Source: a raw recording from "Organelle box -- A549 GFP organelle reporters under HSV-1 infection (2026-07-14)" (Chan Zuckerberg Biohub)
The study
Live A549 human lung adenocarcinoma cells, each well carrying one GFP-tagged organelle marker, are left uninfected or given mCherry-tagged herpes simplex virus 1 (HSV-1) at MOI 3 and imaged every 3 h on a spinning-disk confocal.

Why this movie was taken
It is one field of an infected well (D5), one of 32 infected fields for this marker; 18 uninfected fields serve as controls. The collection follows organelle reporters with and without virus; this field was not chosen for what it shows. Top left: GFP-tagged PNPLA2, a lipid droplet marker (maximum projection, which may not span the cells' whole depth). Top right: label-free phase, reconstructed from brightfield, one plane. Bottom left: the virus's mCherry, which fills infected cells, one plane. Bottom right: Hoechst (DNA), one plane. Six frames, at 0, 3, 6, 9, 12 and 15 h after virus was added; 0.351 µm per pixel. Contrast is fixed, fluorescence is shown with gamma 0.7, and the brightest parts can saturate. Bleaching, drift and focus are not corrected. Cells can move, divide or detach unseen between frames.

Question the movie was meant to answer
Over 15 h after virus is added, do the PNPLA2 signal, cell shape, viral mCherry and DNA stain change, and if so when and in which cells?

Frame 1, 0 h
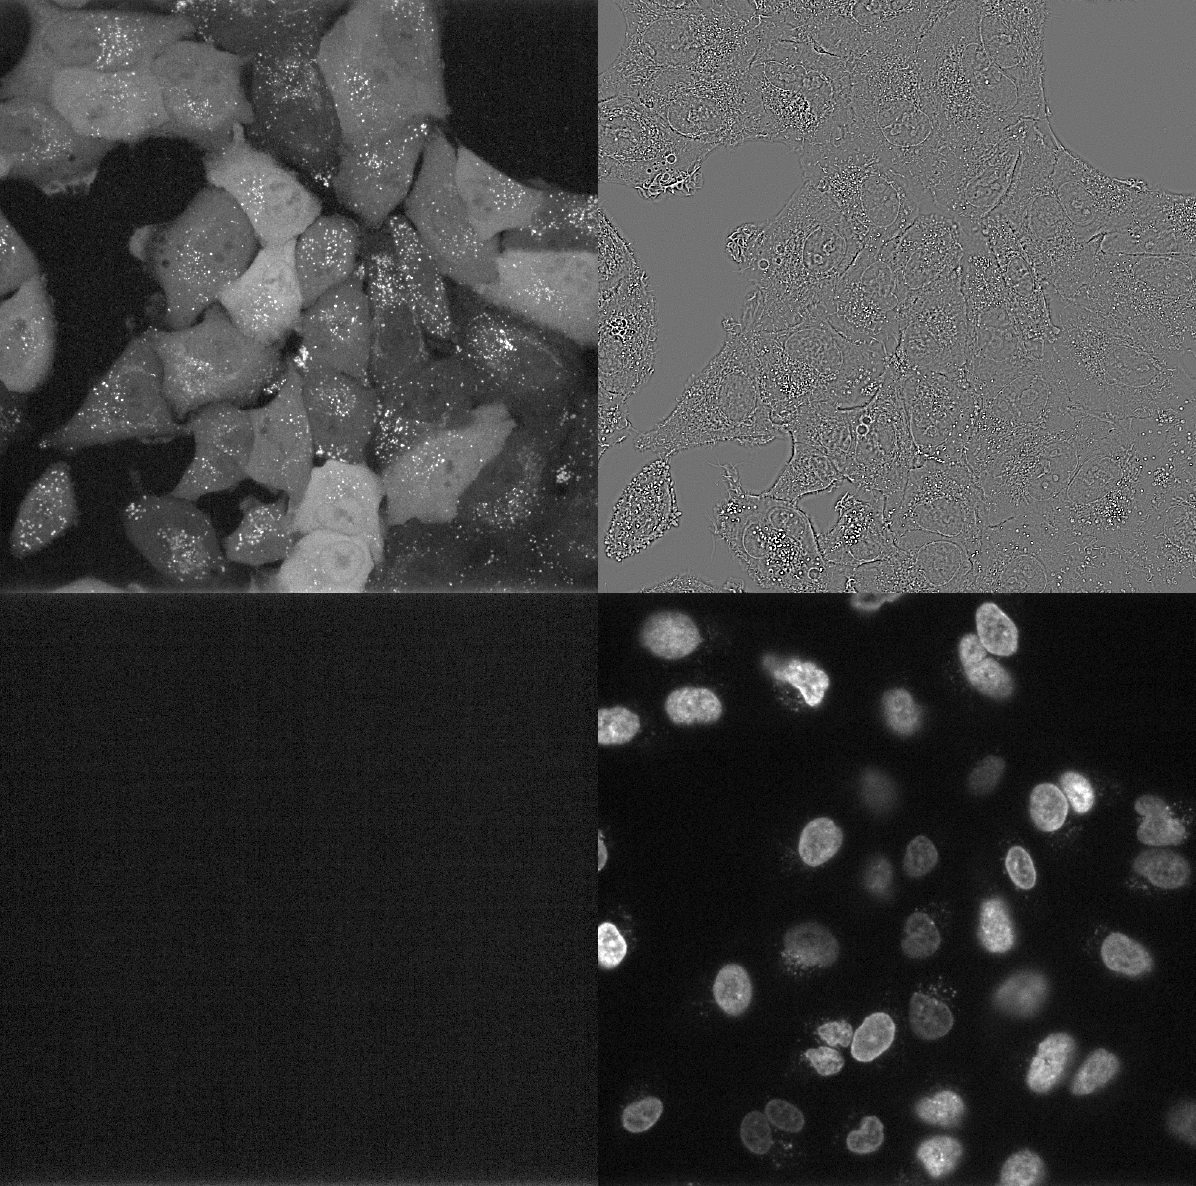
These A549 cells form a flat epithelial island that stores spare fatty acids as triglyceride in lipid droplets. PNPLA2 (ATGL) is the lipase that starts breaking that triglyceride down. It moves between the cytosol and droplet surfaces, so the GFP reports both pools: bright puncta, often clustered beside the nucleus and probably droplets, over a diffuse cytosolic haze. The haze differs severalfold between neighbours, most likely because they express different amounts of the tagged protein, so each cell is best compared with itself over time.

HSV-1 is known to deliver its genome through nuclear pores, express its genes in waves, and replicate in nuclear compartments that push host chromatin aside. At MOI 3, about 95% of cells should receive an infectious particle if the virus spreads evenly. The experiment asks whether droplet-associated PNPLA2 changes as the virus takes over the cell.

At 0 h the cells show no sign of infection. Viral mCherry is at background, as expected before viral genes are expressed. The cells are spread and joined to neighbours, with granular cytoplasm. Most nuclei are smooth ovals with textured chromatin; a few are lobed or paired, a variation that precedes any viral effect. Virus may already be binding, but this frame cannot show it.

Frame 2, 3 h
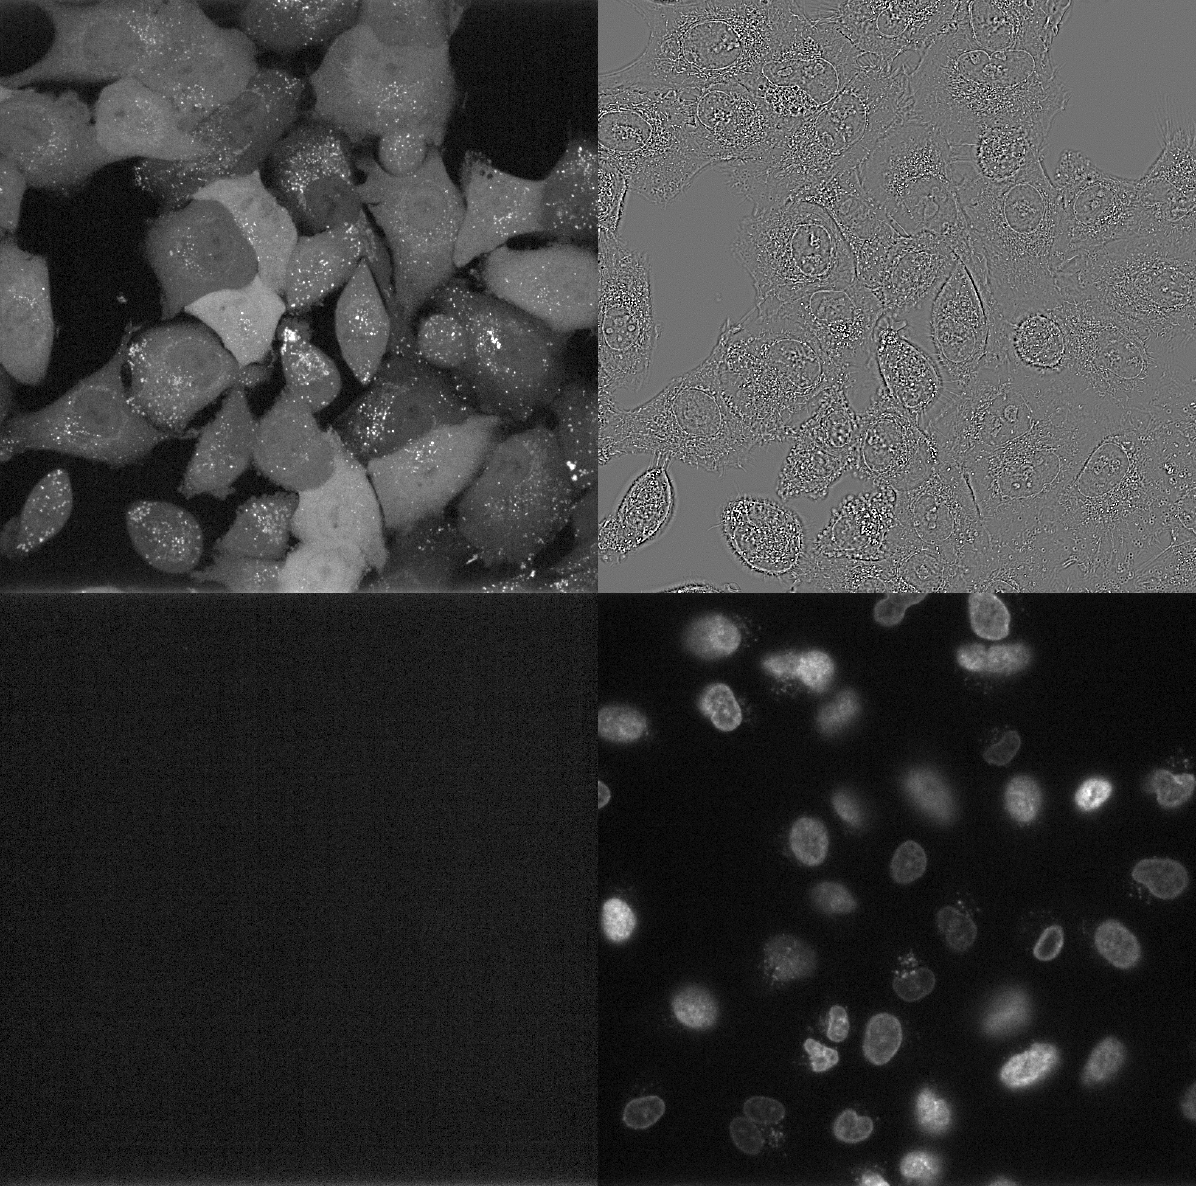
The infection is still almost silent by its own reporter at 3 h: viral mCherry is at background across the island, apart from a barely measurable trace in one compact round cell. HSV-1 immediate-early expression can begin within this time, so the virus may already be inside other cells, with too little mCherry made and matured to detect.

The epithelial island is remodelling. Cells shift past one another, and several draw in their edges. Two compact round cells now stand among spread neighbours, and others have become spindle-shaped or oval with sharp outlines. Two uninfected fields spread further over the same interval, so virus entry or early infection is a better guess than ordinary migration or imaging stress, although this field cannot prove it.

PNPLA2 puncta thin from about 64 to 55 per 1000 µm² of cell while the haze falls only slightly. PNPLA2 may be leaving droplets or droplets may be shrinking, but the uninfected fields lose puncta too, so culture conditions, bleaching or focus are likelier causes than the virus.

A few nuclei show a brighter DNA rim around a dim interior, including the one apparently in the round cell with the mCherry trace. This resembles the chromatin displacement HSV-1 causes later, but a similar nucleus was present at 0 h, so it is weak evidence of replication.

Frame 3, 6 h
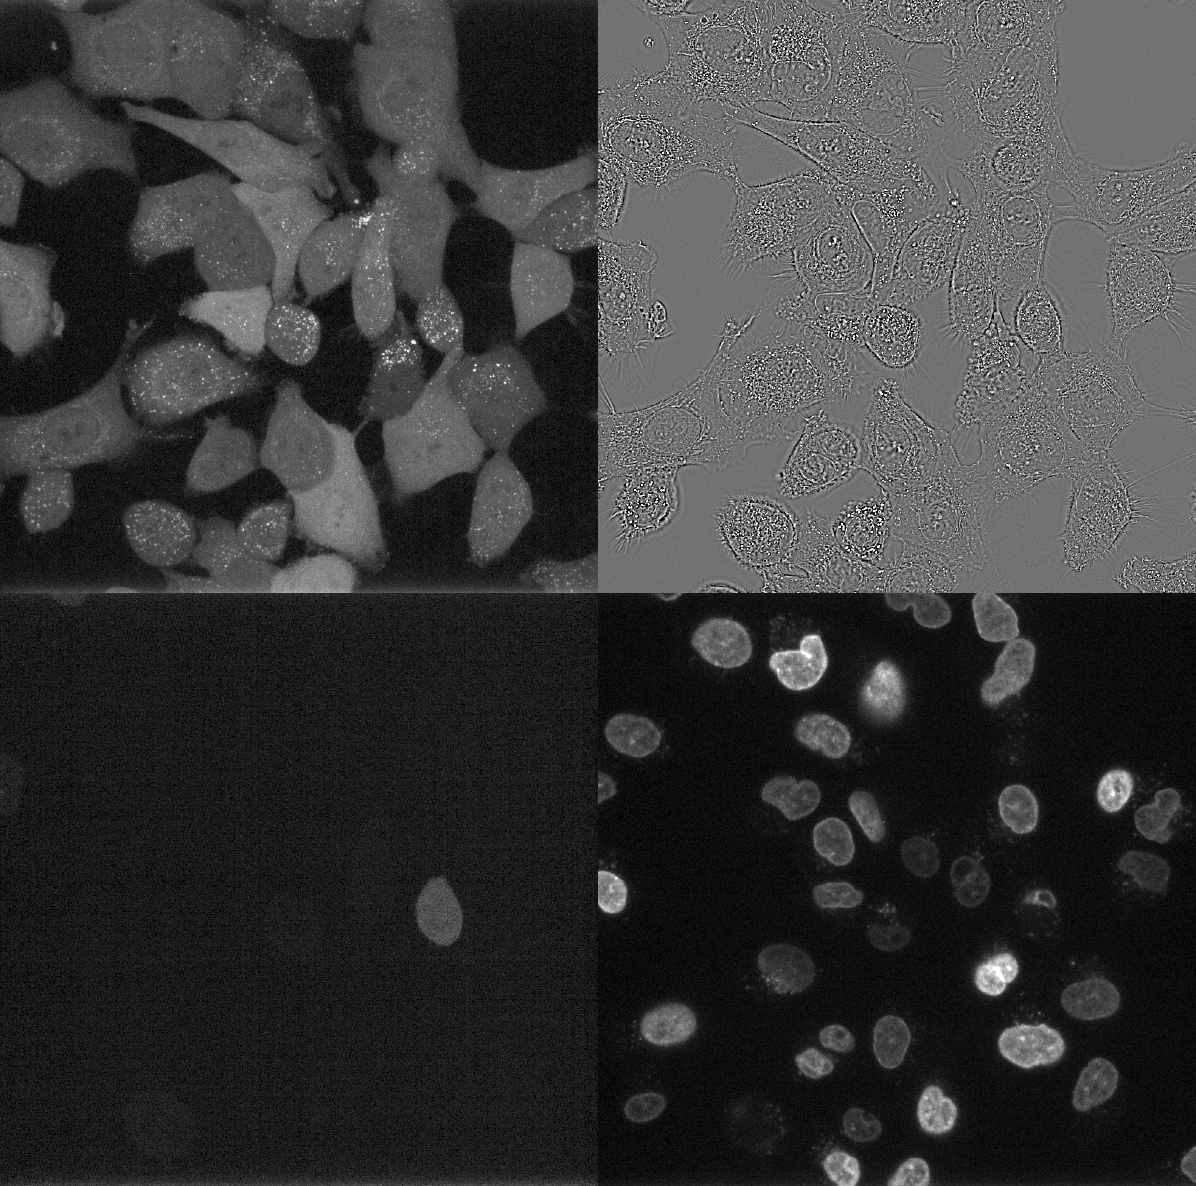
Viral gene expression has now crossed the detection threshold, but very unevenly. One compact oval cell is clearly filled with mCherry, while about five others, including two rounded cells and a spindle cell, are only just above background. Since most cells should have received virus at MOI 3, this spread probably reflects differences in genome dose and in how quickly each cell allows viral transcription; in fibroblasts at a similar dose, cells also vary widely in when and whether they start (PMC6570482).

The brightest cell is probably the round cell that had a rimmed nucleus at 3 h. Its DNA is now a bright crescent beside a dim region, so the earlier rim deserves more weight. Chromatin displaced by viral replication would fit, as would a nucleus deformed by rounding or cut off-centre by the single plane.

Many mCherry-negative cells have also retracted, leaving thin fibres, and cell cover has fallen from about 73% to 59%. Uninfected fields gain cover over these hours, so early infection loosening adhesion before mCherry is visible is likelier than general stress. One mCherry-negative cell is probably dying: its surface is studded with blebs and its DNA is a compact, very bright mass.

PNPLA2 puncta stay dense in the rounded mCherry-positive cells, partly because their volume is compacted, and look sparser in several spread neighbours. Infection has therefore not visibly stripped PNPLA2 from puncta.

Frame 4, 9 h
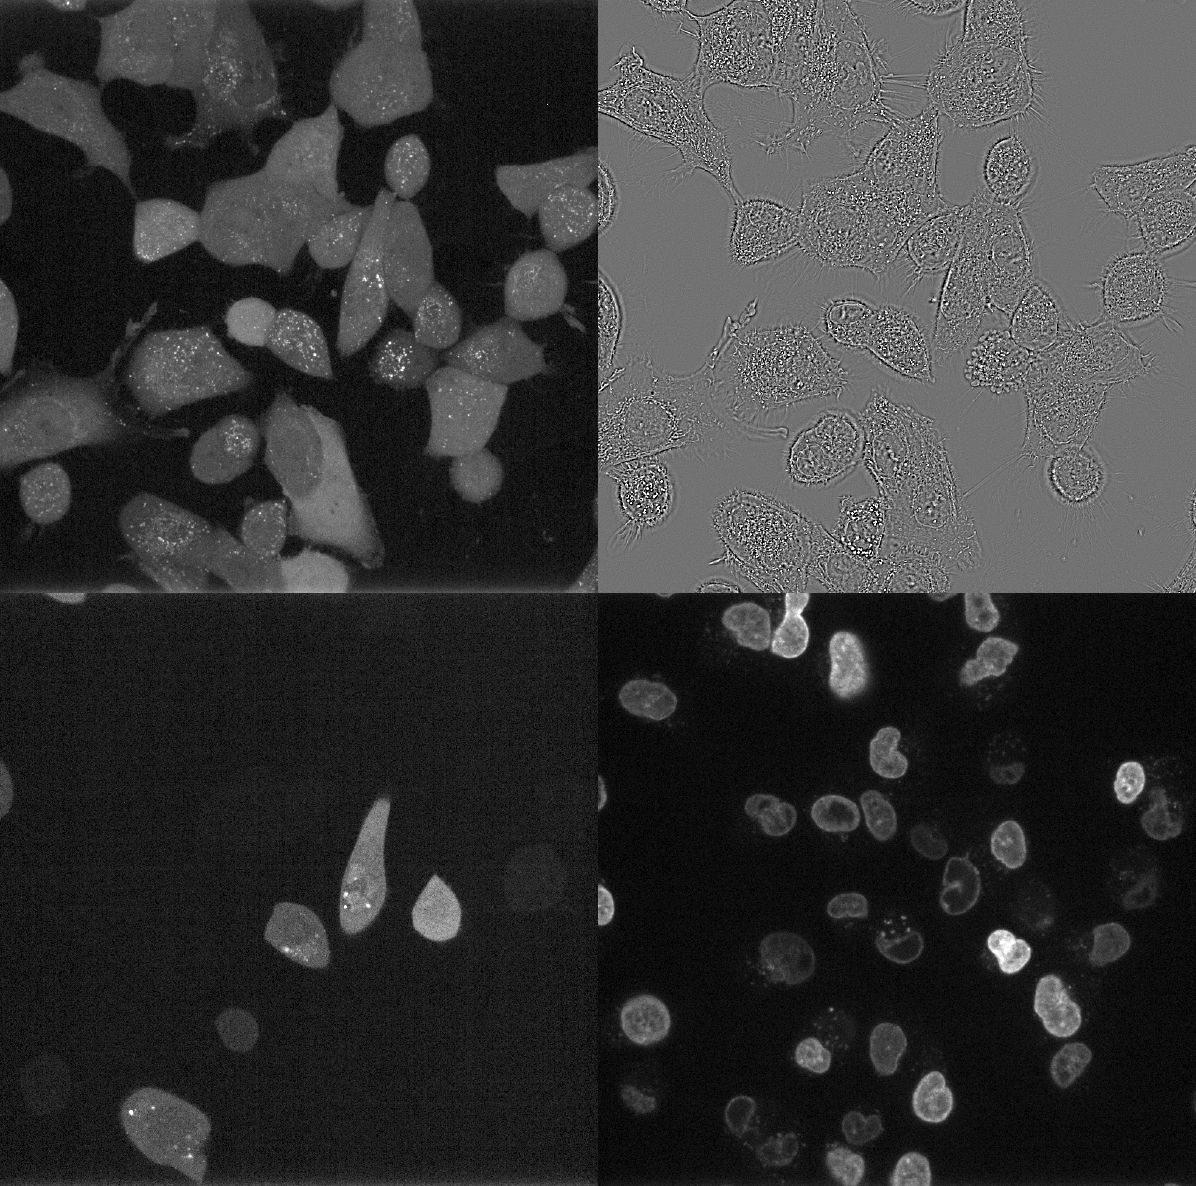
Viral expression has moved from one cell to several, and the infected nuclei now look remodelled. Six cells are clearly filled with mCherry, two of them cut by the field's edge, and several more are faint. The four lying mostly inside the field are the compact 6 h cell, two rounded cells that were faint then, and the spindle cell, which was barely above background. In the last three, DNA is reduced to a thin rim or partial strands around a dim interior, fitting replication compartments pushing chromatin outward. The spindle cell's nucleus was already rimmed at 6 h, so there the nuclear change accompanied only a trace of mCherry. Bright mCherry foci beside or over these nuclei may be viral protein assemblies or reporter in lysosomes.

Two neighbours have probably fused. At 6 h a sharp step of about 1.6-fold in PNPLA2 haze separated them; now the haze is level across one outline holding both nuclei, so their cytoplasm seems to have mixed. Viral glycoproteins can drive this, but mCherry there is barely above background, so the trigger is unproven.

The two formerly round, faint cells have elongated as mCherry rose, so rounding is not a one-way step. The compact cell's DNA has almost left the plane, making its earlier crescent weaker evidence. Several dark or faint cells have rounded, and cell cover has dropped to about 43%. The blebbing mCherry-negative cell is now a knobbly ball with bilobed, bright DNA.

PNPLA2 puncta remain bright in the spindle cell and one newly bright neighbour, but look sparser in many dark cells, so their loss does not track mCherry.

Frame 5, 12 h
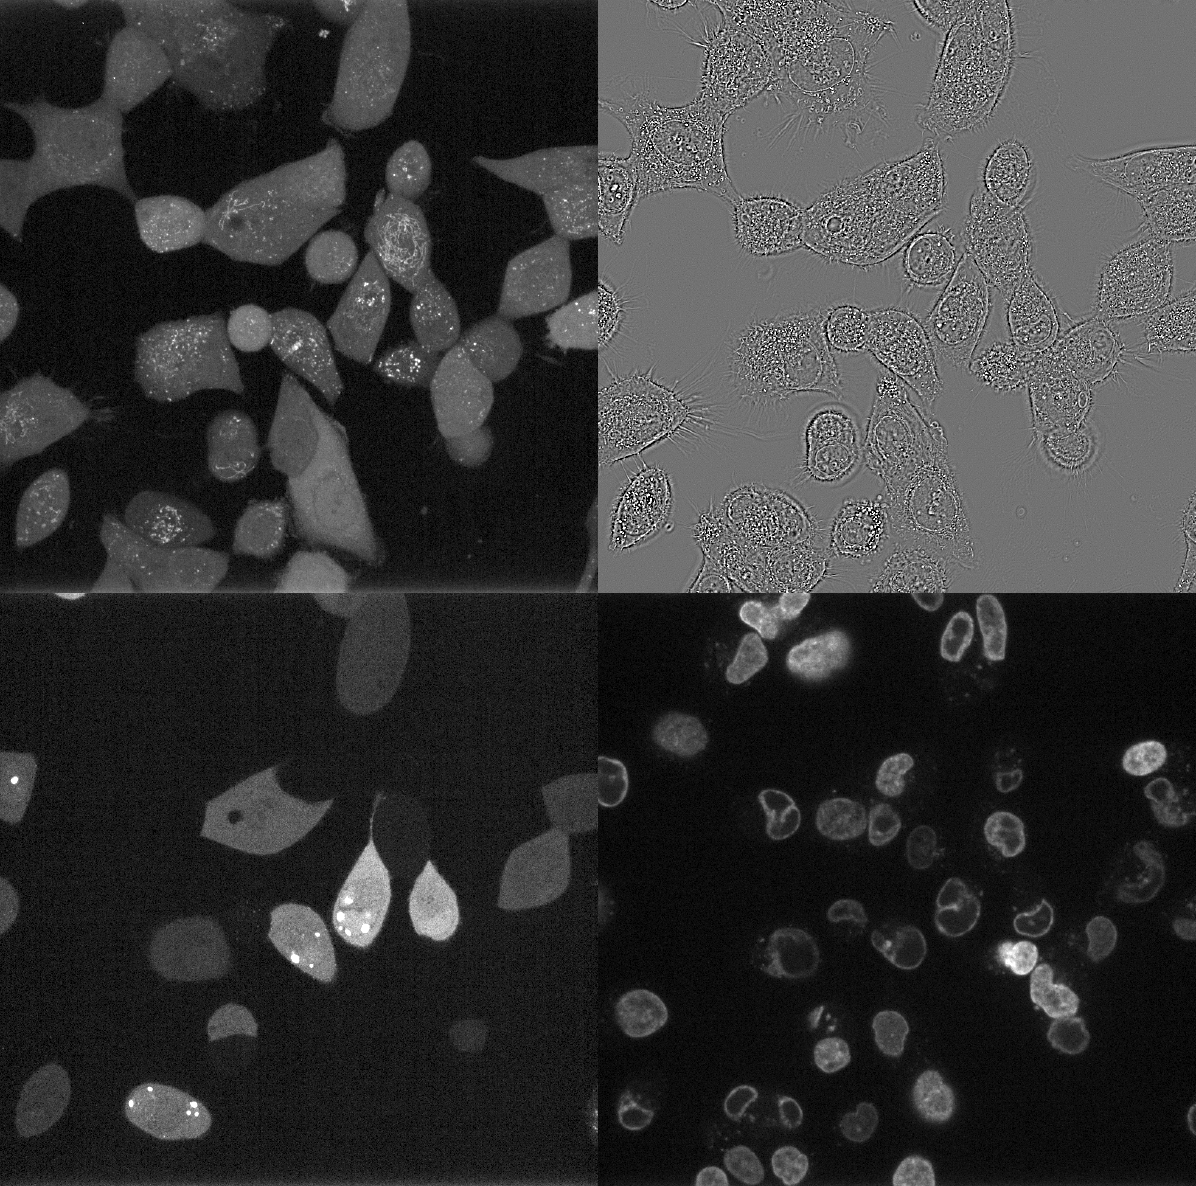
Infection has become widespread, and the lead cells are well into the late stage. About seventeen cells hold clear mCherry and two more are faint; some, including the large spread cell that was barely above background at 9 h, have risen steeply within 3 h. That cell is the probable fusion product: mCherry is equally bright around both of its nuclei, as a shared cytoplasm would give. Its signal stops sharply at a dark neighbour, so staggered expression is more likely than leakage between cells.

In three bright cells the mCherry foci have enlarged and lie within or on the DNA rims, apart from the PNPLA2 puncta, favouring nuclear viral assemblies over lysosomes. More nuclei are hollowed, including one in a round mCherry-negative cell, so chromatin displacement may precede detectable reporter, although early cell death can also push chromatin outward. The first bright cell's DNA is back in plane as a thin crescent, restoring weight to its 6 h crescent. The spindle cell has shortened, leaving a retraction thread.

PNPLA2 now also lies in coarse strands, some curled around nuclei, in several cells. These could be aligned droplets or PNPLA2 on another membrane. They occur in positive, faint and at least one mCherry-negative cell, and uninfected cells hold finer curved arrays beside the nucleus, so a viral cause is unproven.

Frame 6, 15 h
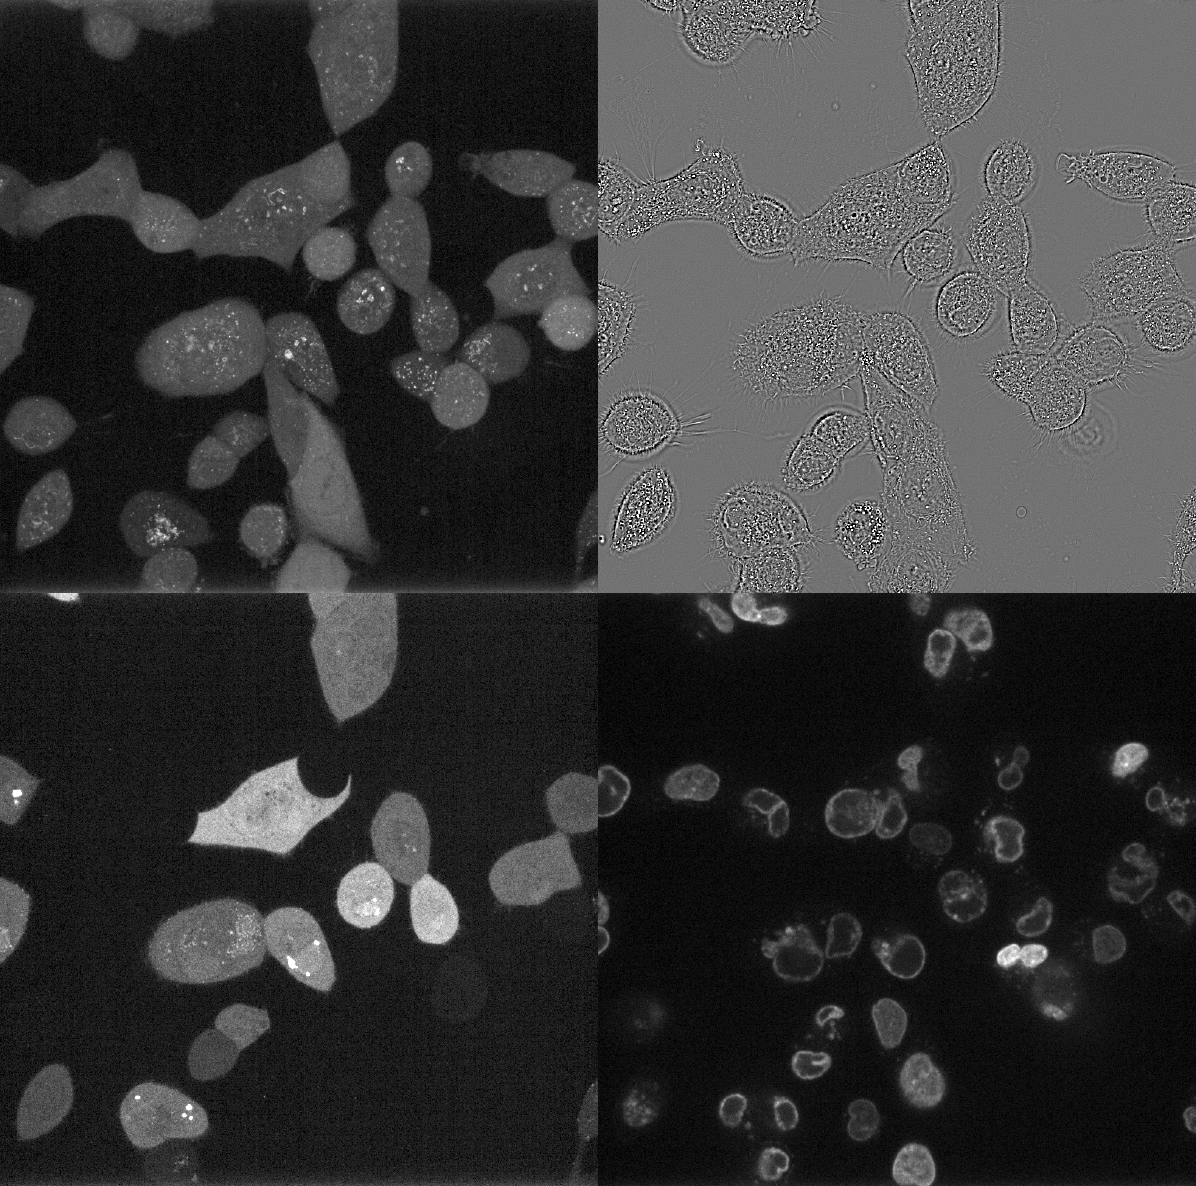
Infection is now the prevailing state. About eighteen cells hold clear mCherry and two are faint, hardly more than at 12 h, so the rise now comes mainly from cells already expressing. It is fastest in recent starters: the large spread cell has tripled and rivals the early cells, whose signal has roughly plateaued (about 15% gain or less). It remains flat and attached, so strong expression does not require rounding. One small round positive cell has left the plane, and a blurred ring nearby suggests it is detaching.

The former spindle cell has rounded and its smooth DNA rim has become beaded, suggesting late chromatin collapse or early death. Its mCherry foci have become a dimmer cluster, through dispersal or movement out of plane.

The wide cell has probably fused with its small, mCherry-negative round neighbour. They share one outline, the neighbour's brighter PNPLA2 haze has levelled with the wide cell's, and mCherry is continuous around two rimmed nuclei, with fine foci near both. Simple overlap would have left the bright haze visible. HSV-1 glycoproteins can drive such fusion (PMC8472851).

PNPLA2 strands have given way to puncta or haze in several cells, including the one where they encircled the nucleus as mCherry rose. A mCherry-dark cell now shows a curled array, so the strands look transient and still not clearly viral. Puncta persist in bright and dark cells alike, and their average density has fallen about as much in uninfected fields, so this field shows no uniform PNPLA2 response to infection.

